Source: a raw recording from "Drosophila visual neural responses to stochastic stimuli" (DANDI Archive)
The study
The authors image neurons of the motion-detection circuit in the optic lobe of living Drosophila during visual stimulation, and alter ion channel expression in single cell types to ask how the timing of excitatory and inhibitory inputs sets the speed tuning of motion detection.

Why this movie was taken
It is one of many recordings. By its label it is a genetic control: CT1 driver (CT1 is an amacrine cell inhibitory to T4) with no manipulation, in a female. Direction-selective T4 (light edges) and T5 (dark edges) neurons carry GCaMP6f, brighter when calcium rises; two-photon, 930 nm. Left: fluorescence, fixed contrast. Right: dF/F against each pixel's 25th percentile in this clip, black -25.6% to white +354.3%. The clip is 0 to 59.69 s, raw frames 1-780 of 12762, 4 averaged per frame (about 0.31 s), so faster changes are blurred; times assume the stated 13 Hz (the series header says 3 Hz). Random gratings were among the session's stimuli, but what was shown in this clip and when is not stored. Stored frames appear already motion-corrected, so black margins and jumps can occur; stripes or uniform flicker are probably stray stimulus light. No scale; orientation may be rotated or mirrored. The clip was not chosen for its content.

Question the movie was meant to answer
In this control, do the T4 and T5 calcium signals change during the session, and if so where and when?

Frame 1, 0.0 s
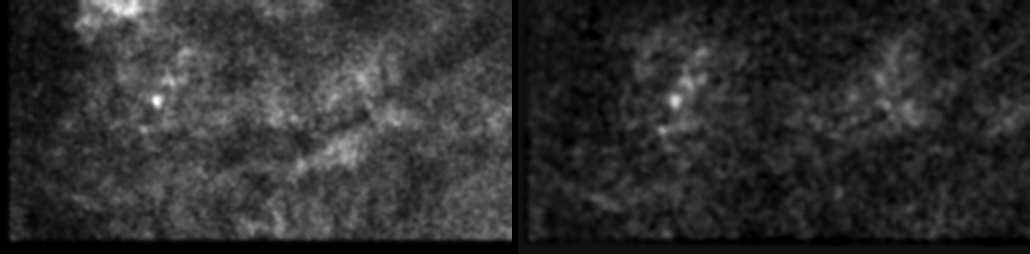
T4 and T5 cells are the fly's first direction-selective neurons. T4 dendrites in the medulla compute motion of light edges and T5 dendrites in the lobula that of dark edges. Each compares excitatory and inhibitory inputs offset in space and time, then sends an axon to one of four lobula plate layers, sorted by preferred direction. CT1, a wide-field GABAergic amacrine cell, contacts T4 in the medulla and, with even more synapses, T5 in the lobula (PMC6338461); the timing of such inhibition is thought to help set speed tuning. Here CT1 is unmanipulated, so the responses should reflect the intact circuit. GCaMP6f reports calcium in T4/T5 processes, and the mesh of fine processes is probably lobula plate neuropil, though the layers cannot be assigned.

At the start, most of this arbor is near its low calcium level, with activity confined to a few places. One small spot and a short string of neighbouring puncta stand well above their own baseline in dF/F, probably axon terminals of one or a few cells. A second, looser group of processes across the neuropil is weakly elevated. The very bright patch at the tissue edge is barely raised in dF/F, so it reflects densely labelled processes, cell bodies or high resting calcium rather than a current response. Whether a stimulus drives the active spots cannot be told from one frame.

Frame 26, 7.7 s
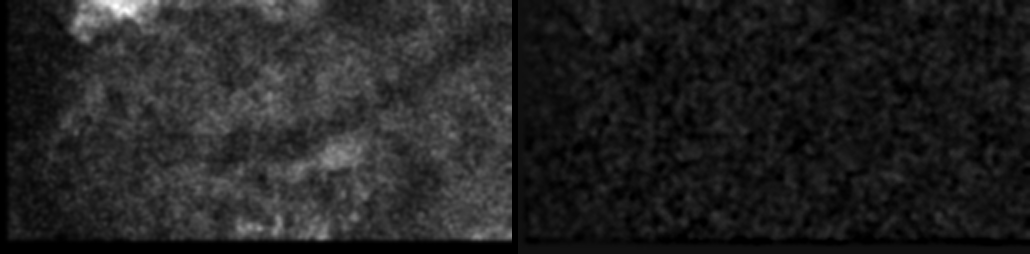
The active T4/T5 processes return to baseline within about 2.5 s, and the arbor then stays quiet. Activity first passes between neighbours: within 0.3 s the brightest punctum falls from about 280 to 85% dF/F, while a punctum farther along the same string, already moderately active, rises to match its starting level and stays the stronger until about 2 s. The looser group shifts as it fades and is near baseline by 1.2 s, and a thin process near the far margin is briefly raised at 0.3 to 0.6 s. The persisting mesh and edge patch argue against a large focus shift and support reading that patch as resting label.

Such a fall fits calcium being pumped out of the cytosol once drive stops, with GCaMP6f releasing its calcium over a few hundred milliseconds. Because lobula plate terminals are known to be retinotopic, the shift along the string could reflect a moving feature exciting neighbouring columns in turn. The silence probably means no effective motion drive: in three other control flies of this dataset activity at the clip start also dies away within about 2 s and stays low until nearly 8 s, although the stimulus is not stored.

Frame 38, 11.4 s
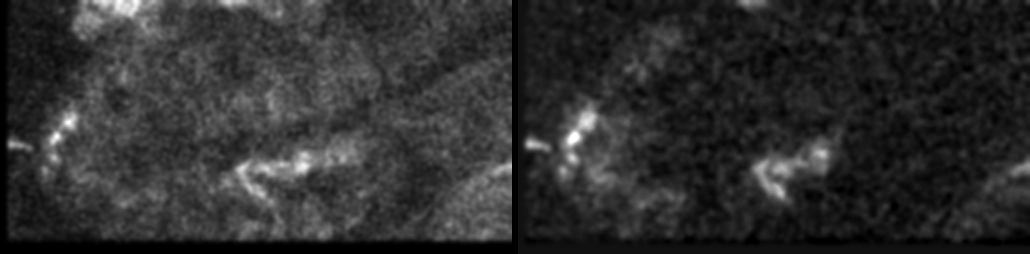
T4/T5 processes become active again after the quiet spell, but in separate groups with staggered onsets. Faint calcium rises at 9.2 to 9.5 s, at one margin of the arbor and in its middle, are followed by 10.2 s by a strong response in a hooked neurite and its adjoining beaded branch. The hook peaks near 10.5 s at over 300% dF/F and declines slowly, still at about 200% at 11.4 s, and the margin group also stays raised, without either moving. A small patch at the tissue edge, separate from the brightest one, joins from 10.5 s. A distant string of puncta and a short process beside it are still at baseline at 10.8 s, rise at 11.1 s and are among the strongest signals at 11.4 s, with weaker elevation in surrounding neuropil.

Calcium probably enters through voltage-gated channels as excitation depolarizes the cells. The sustained central signal suggests continued drive, although slow GCaMP6f decay contributes. Because the hook and margin group hold their places while the string starts later and far away, separate cells preferring different directions are more likely here than one feature crossing the field. The staggered, local rises in steadily held landmarks are not what refocusing would give.

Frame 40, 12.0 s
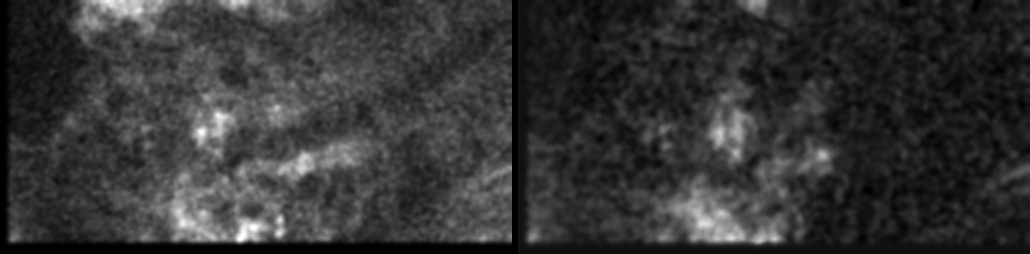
Calcium activity moves across the T4/T5 arbor within about 0.6 s, from the outer string of puncta toward the hooked neurite. At 11.7 s the string and the short process beside it have fallen by more than half, while a broad cluster of neighbouring neuropil and a few puncta above it rise strongly. By 12.0 s the elevated zone has advanced further inward along the lower margin, and another cluster has risen next to the hook. The hook itself has faded, with the beaded branch's far end still raised.

This orderly advance strengthens the idea of a moving edge or grating bar exciting retinotopically neighbouring columns in turn, each cell active only briefly as it passes. The string falls to a little under half its level per frame, which the indicator could follow: the related jGCaMP7f has a half-decay near 0.28 s in fly imaging (PMC10060165), so no focus change is needed and the landmarks hold still. Activity sweeps at the same time in three other control flies, so the drive is probably a shared stimulus. Without its timing, the sweep cannot be tied to a particular motion direction, or to T4 rather than T5.

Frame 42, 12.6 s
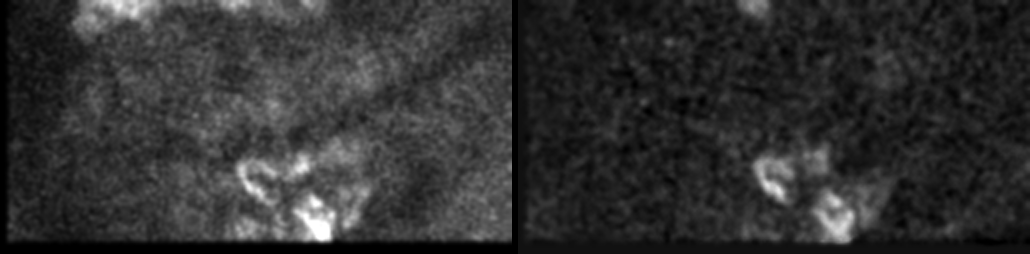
The calcium wave continues through the T4/T5 arbor, reaching the hooked neurite and then processes beyond it. By 12.3 s the cluster beside the hook and the outer part of the lower-margin zone have largely faded. The hook, weak at 12.0 s, is strong again along with a thin process running from it toward the margin. By 12.6 s a compact group farther along that margin is among the strongest signals and its neighbour is weakly raised, while the beaded branch's end declines. Higher in the neuropil, a faint diagonal band at 12.3 s lies ahead of the faded cluster and is nearly gone by 12.6 s.

Parallel advances at two levels fit an extended edge or bar crossing a retinotopic map better than unrelated events. The hook's second rise in about two seconds could reflect another grating bar or a change in motion, but the stimulus is unknown. Its sudden sharpness allows a small focus contribution.

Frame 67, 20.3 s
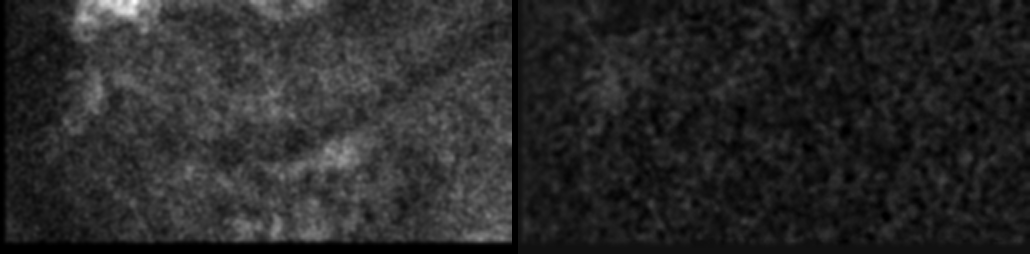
The T4/T5 processes complete a sweep of the whole arbor, fall silent for several seconds, then begin to stir at the opposite side. From 12.9 to 13.2 s the compact group on the margin declines as an oblique band farther out rises, and by 13.5 s this band near the far border is the strongest signal, peaking at about 170% dF/F. It slides to the border itself by 13.8 s, when the hooked neurite, its beaded branch and the margin group are nearly at baseline, and is gone by about 14.2 s. Calcium has thus crossed from the outer string to the far border in about 2.5 s at a fairly steady pace, as a feature leaving the field would drive it.

From about 15 to 20 s no process stands clearly above baseline, while the edge patch and an oblique central process stay visible, so the imaging plane has held. Three other control flies are also quiet from about 15 to 21 s, which supports stimulus epochs alternating with blank or ineffective periods, although the stimulus is not stored.

At 20.3 s processes below the edge patch brighten slightly, with weak, diffuse dF/F. This may be the onset of another response, but one faint frame cannot establish it.

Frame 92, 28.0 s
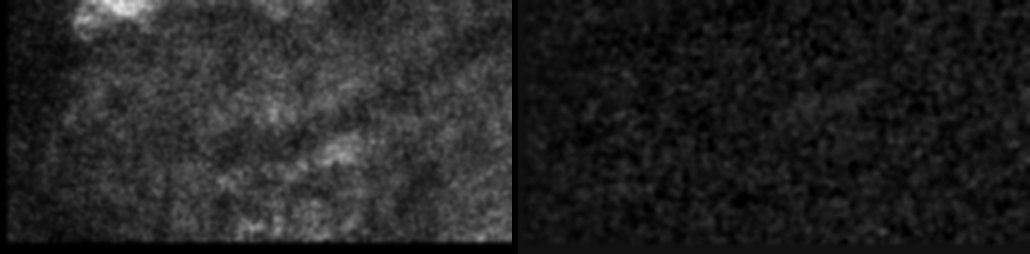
A weaker wave of calcium crosses the T4/T5 arbor in under 3 s, travelling the same way as the sweep at 11 to 14 s. The weak rise below the edge patch lasts only to about 20.6 s. At 23.4 s the outer margin, around the string of puncta, is faintly raised, and by 23.7 s the neuropil below the edge patch. From 24.0 s a punctum in the upper neuropil rises, reaching about 180% dF/F at 24.3 s. Processes at the lower margin follow at 24.6 s, among the strongest signals of the bout at about 250%. They give way by 25.2 s to neighbours farther out, and by 25.5 s to a broad oblique band on the side away from the edge patch, which reaches the border at 25.8 s. By 26.2 s the band is at baseline, with only a weak spot left near the lower margin, and at 28.0 s the arbor is essentially silent.

The steady advance at two levels fits an extended edge or bar crossing the retinotopic map again. The wave starts 12.3 s after the earlier one and recruits about a third of its area, and sweeps appear near this time in three other control flies, so a repeated stimulus that drives these cells less well is the likely cause. The upper punctum stays raised for over a second, so its cells receive longer drive. The landmarks persist, arguing against refocusing.

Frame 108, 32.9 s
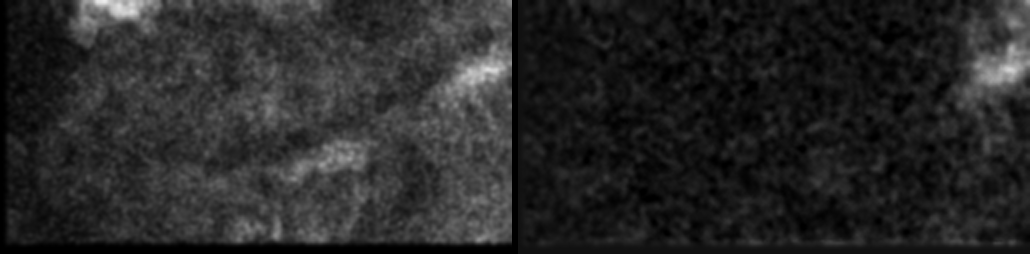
Most of the T4/T5 arbor stays silent for about four more seconds, then one group of processes at the border opposite the edge patch responds strongly. Before that, a small cluster at the lower margin is weakly raised at 28.9 s. A faint trace just inward of it remains at 29.5 s and is nearly gone by 30.5 s, so only a few terminals were briefly active.

The border group is at baseline at 32.0 s. By 32.9 s it has a bright oblique core with weaker elevation around it, so calcium climbed in under a second. The core and diffuse surround probably combine strongly driven terminals with less active neighbours. The field edge cuts the group off, so more active cells may lie outside.

The edge patch and central oblique process hold their places, favouring a real response over refocusing. A moving feature entering this part of the retinotopic map could explain the confined onset, but no travel is visible yet and the stimulus is unknown.

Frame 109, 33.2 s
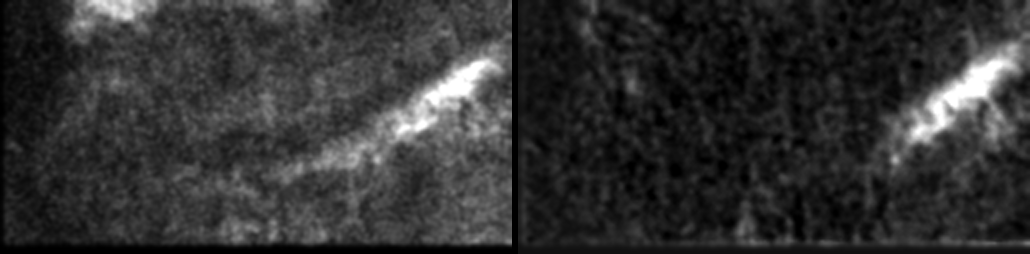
The T4/T5 response at the border grows and spreads inward within about 0.3 s, recruiting a continuous oblique strip of processes. Calcium is now highest in a stretch inward of the 32.9 s core, which was near baseline then, while the core's outer end and the diffuse neuropil above it have weakened. Thin side processes below the strip are moderately raised, and a punctum beyond its inner tip is just detectable.

The strip lines up with the central oblique process, which itself shows little dF/F, so both may belong to one layer or axon bundle with only part of it driven. Inward recruitment with loss behind fits a feature moving over neighbouring columns, as in the earlier sweep, but two frames cannot exclude near-simultaneous firing of many cells. The strip's new sharpness, a slightly altered central process and faint traces near the edge patch suggest a small tissue or focus shift, unlikely to explain so large a local rise.

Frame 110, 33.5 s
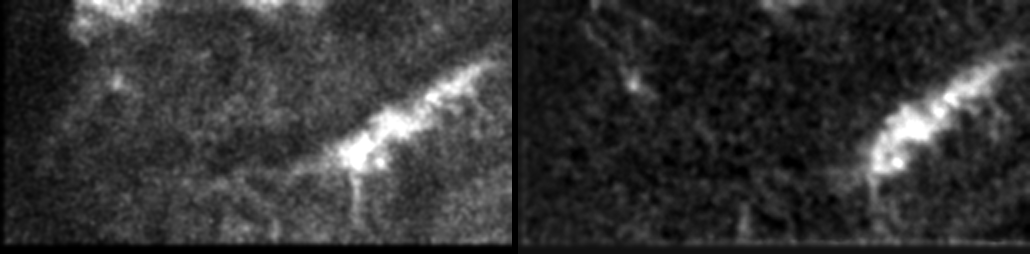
The calcium wave keeps travelling inward along the oblique strip of T4/T5 processes. The stretch near the inner tip, weak at 33.2 s, is now among the strongest, including the site of the faint punctum. The outer stretch has dropped to moderate levels, and a thin process descending from the inner end has also lit up. This third successive inward step makes near-simultaneous firing less likely and strengthens the case for a feature crossing neighbouring columns, with trailing cells losing calcium as their drive ends. The active zone now takes in the outer part of the central oblique process, supporting the idea that both belong to one layer or bundle.

Far away, a punctum below the edge patch and thin processes above it rise more clearly, perhaps driven by another part of the same stimulus. A neighbouring patch at the tissue edge also brightens slightly, so a small tissue shift may contribute there, but it would not explain the ordered advance along the strip.

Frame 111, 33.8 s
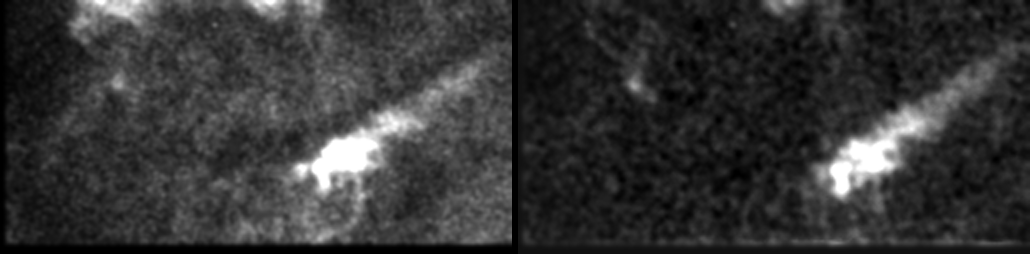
The calcium wave takes a fourth inward step, and T4/T5 processes just beyond the former inner tip are now among the most active in the arbor. A lobed cluster there, close to baseline at 33.5 s, has risen strongly, while the middle of the strip has dropped to moderate levels and the outer stretch near the border is weaker still. This graded tail is what a passing drive should leave behind: the cells excited earliest have had longest to clear calcium and for GCaMP6f to release it. The compact, lobed shapes are probably clustered axon terminals, which would release transmitter onto lobula plate neurons in the same order.

The descending process has faded and a thin loop shows nearby, so a slight focus change may contribute there. The punctum below the edge patch stays raised but somewhat weaker, and the thin processes above it are fading, so that distant response is not following the strip's advance.

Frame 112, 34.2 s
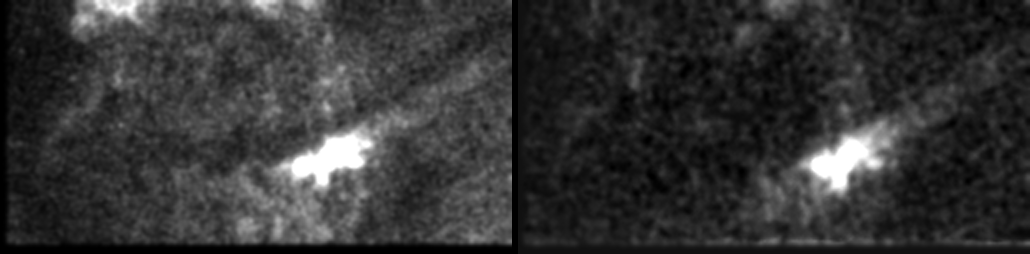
The wave takes a fifth, shorter inward step, and the T4/T5 processes behind it fall quiet. A lobe at the cluster's inner end, only weakly raised at 33.8 s, now joins the strongest signals. Its lower neighbour stays strong, while the cluster's outer half drops to moderate levels apart from one small punctum. The strip back to the border is nearly at baseline, so calcium there has largely cleared within about a second of its peak, as expected once excitation has passed and GCaMP6f is releasing its calcium.

Because old and new lobes are active together, neighbouring terminals' responses overlap; slow indicator decay probably adds to this, and the clipped display hides which lobe is higher. Neuropil farther inward, toward the lower margin, rises weakly and diffusely, perhaps the next cells being recruited.

The punctum below the edge patch is almost back to baseline, so that distant response was brief and ended separately from the wave.

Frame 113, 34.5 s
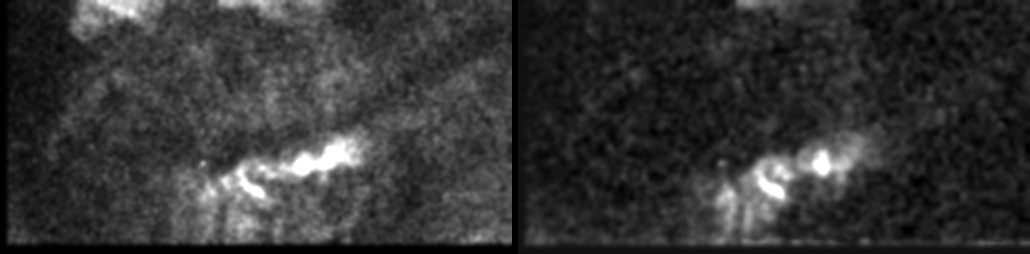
The calcium wave takes a sixth inward step, and the T4/T5 processes that were only faintly raised at 34.2 s become strongly active. A short curved process there, in the place and shape of the hooked neurite that responded at 10 to 13 s, now rivals the cluster's strongest signal, with several thin parallel neurites toward the lower margin moderately raised. This supports the earlier suggestion that the diffuse rise marked the next cells being recruited. The hook is thus driven by waves travelling in either direction, so it probably holds overlapping terminals with different preferences, or cells that are not fully direction-selective.

Within the cluster, the inner lobe, the last to join, remains strong, while the outer and lower lobes have dropped to weak or moderate levels. Order of decay thus follows order of recruitment, as expected if a moving feature excites each column briefly. The outer part stays bright in raw fluorescence despite low dF/F, so much of that signal is probably resting label.

The cluster's fall within 0.3 s is within reach of calcium removal and GCaMP6f decay, though the clipped display hides its true size.

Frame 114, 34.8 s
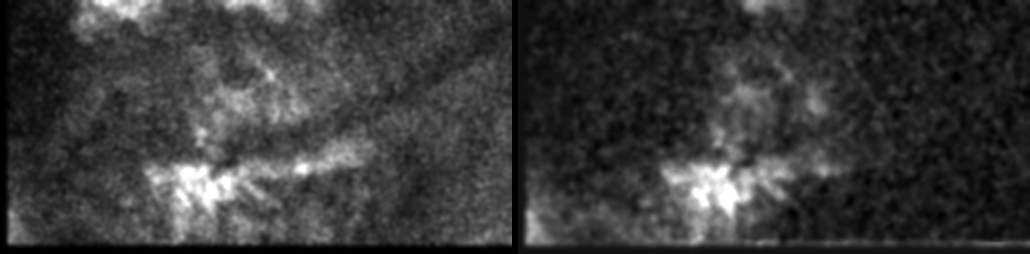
The calcium wave takes a seventh inward step, and it now recruits a broader group of T4/T5 processes than before. The parallel neurites that were only moderately raised at 34.5 s, and the neuropil joining them, form a dense, branched cluster that is the strongest signal in the arbor. Behind it, the curved process has dropped to moderate levels and the inner lobe to less than half its former level, so decay still follows the order of recruitment. Overlapping branches probably belong to several neighbouring cells.

A second, weaker group rises at the same time in the neuropil between this cluster and the edge patch, as a loose loop with a few compact spots. Like the two-level advance at 12 s, this could be one extended edge or bar driving another part of the map, perhaps another layer. Processes at the far lower corner rise too, to about 200% dF/F, and a patch on the tissue edge is raised as it was at 11 to 13 s. Both also responded during the earlier sweep, while the resting texture away from the wave keeps its pattern, so they are probably further driven processes cut off by the field edge rather than signs of refocusing.

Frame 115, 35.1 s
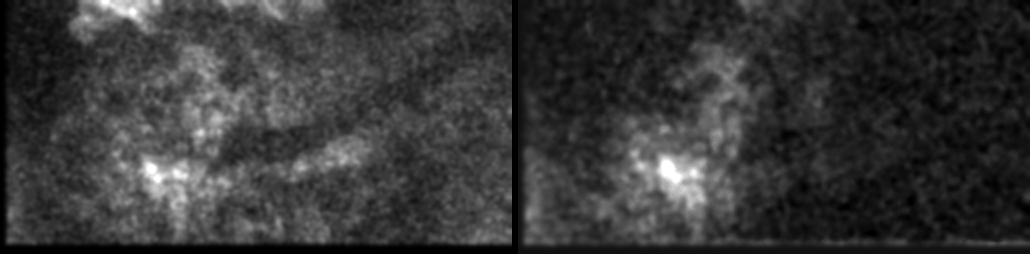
The calcium wave takes an eighth step away from the border where it began, and the T4/T5 response narrows to the leading end of the branched cluster. A compact lobe there, only moderately raised at 34.8 s, is now the strongest signal. The trailing branches that dominated then have dropped to weak or moderate levels, and the strip behind them is near baseline in dF/F although still visible in raw fluorescence, as resting label would be. Neuropil just ahead of the lobe rises diffusely, probably the next terminals being recruited.

The second group, toward the edge patch, shifts the same way: its trailing spot has nearly faded while processes farther along form a weak, continuous band with the cluster. This parallel advance strengthens the idea of one extended edge or bar crossing the map. The far corner and the neighbouring edge patch decline together, as cells would whose drive has passed, and the resting texture behind the wave holds its pattern.

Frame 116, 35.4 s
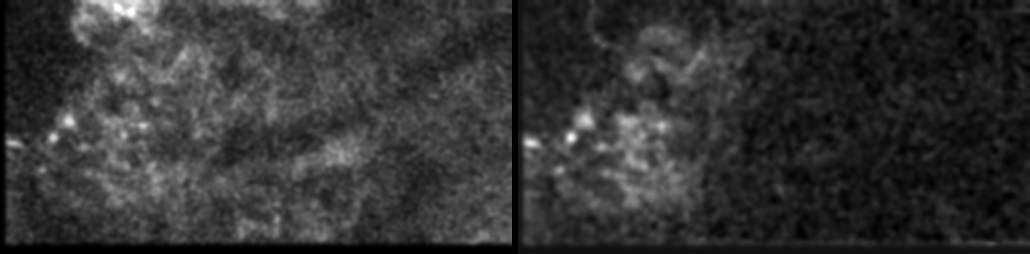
The calcium wave takes a ninth step and reaches T4/T5 processes at the arbor's outer margin, beyond the branched cluster. A few separate puncta there, not distinct at 35.1 s, are now the strongest signals. Between them and the old lobe, a mottled patch of small spots is moderately raised, probably many terminals of neighbouring cells. The lobe itself has fallen from the peak to weak or moderate levels, and everything behind it is at baseline. The second group also advances, into an arched process and compact spots just below the edge patch, so both levels still move together, as an extended edge or bar would drive them.

The puncta and the short process beside them are the string active at 11.4 s, by position and shape. It was then among the first processes the sweep reached and is now among the last, so this wave runs opposite to that sweep, probably because stimulus motion has reversed.

The lobe's fall to about 40% of its level in one frame is close to what the indicator allows (half-decay about 0.28 s for the related jGCaMP7f in fly imaging, PMC10060165), and resting processes hold still, so the step looks like real travel.

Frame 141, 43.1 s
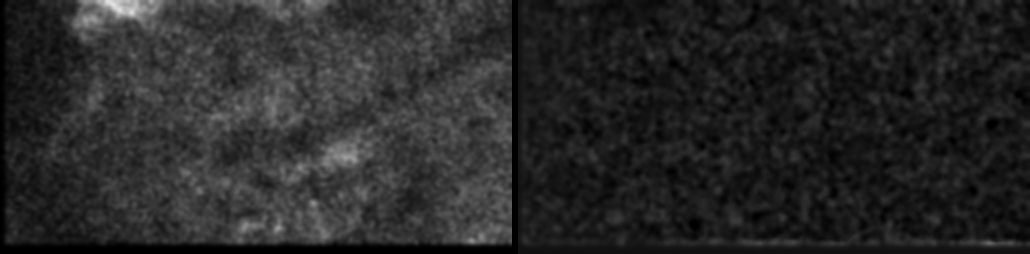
The calcium wave ends at the arbor's outer margin, where the T4/T5 puncta give their strongest response before the arbor falls silent for several seconds. At 35.7 s the string of puncta and the short process beside it reach about 350% dF/F, with a weaker patch just below the edge patch, while the mottled patch is already nearly at baseline. The two levels thus finish as one front along the margin, as expected if a single extended edge or bar drove both. The string then decays in place, to about half by 36.3 s, to weak by 37.2 s and to baseline by about 38.5 s. From about 39.4 to 43.1 s nothing stands clearly above baseline.

The front itself crossed the field in about 2.8 s, and the lingering tail is the last terminals clearing calcium. Their decline is slower than that of cells behind the front earlier, so they probably kept some drive, as would happen if the feature slowed, stopped or lingered in their receptive fields. The edge patch and central process persist, so the silence is unlikely to be lost focus. The wave occurs at nearly the same time in three other control flies, which points to a shared stimulus, although what was shown is not stored.

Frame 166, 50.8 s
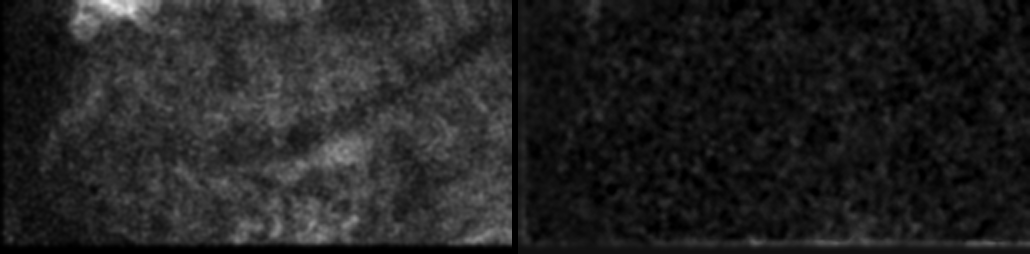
A second wave crosses the T4/T5 arbor in the same direction as the one from 33 s, but recruits far fewer processes. At 45.2 s a punctum at the border opposite the edge patch and the beaded neurite below it respond strongly, both having been at baseline at 44.9 s. As they fade, the oblique process inward of them rises at 46.2 s and peaks at 46.5 s at about 240% dF/F. At 47.1 s a cluster beyond its inner end reaches about 210%, by 47.4 s weaker signals lie farther along, and at 47.7 s neuropil below the edge patch is modestly raised. An upper punctum, the one active at 24 to 25 s, stays weakly raised from 47.1 to about 49.5 s without moving. By 50.8 s the arbor is at baseline.

The front crosses in about 2.5 s, close to the 2.8 s of the 33 s wave and starting 12.3 s after it, so similar motion across the map is likely. Its peak area is only about a fifth as large. The 25 s sweep was likewise weaker than the one at 11 s, and in two other control flies the second sweep of each pair is also weaker, so a difference in the stimulus, perhaps contrast polarity, explains this better than the fly's own state.

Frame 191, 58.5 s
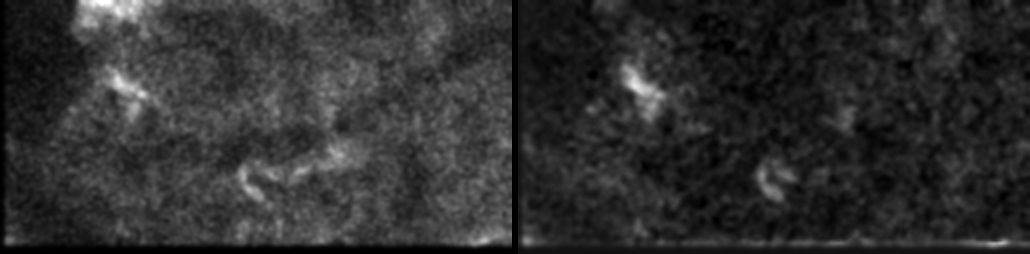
The T4/T5 processes stay silent for over six seconds, then respond at several separate sites. Nothing stands clearly above baseline through 57.2 s. At 57.5 to 57.8 s diffuse activity appears first near the lower corner farthest from the edge patch. By 58.2 s a compact, branched process below the edge patch has risen sharply, with weak activity in the near lower corner, and by 58.5 s it is stronger still while the hooked neurite at the inner end of the central oblique process is moderately raised.

The far corner leading and the hook following resembles the opening of the bout at 9.2 s, which also began at separate sites instead of as a travelling front. Cells at these sites probably receive excitation from motion in a direction other than those of the two pairs of sweeps. This bout begins 12.3 s after the last sweep started, the same interval that separates the two sweeps of each pair, and three other control flies also become active at about 57 s, so regular stimulus epochs are likely. The edge patch and central oblique process largely hold their places, so a focus change is an unlikely cause.

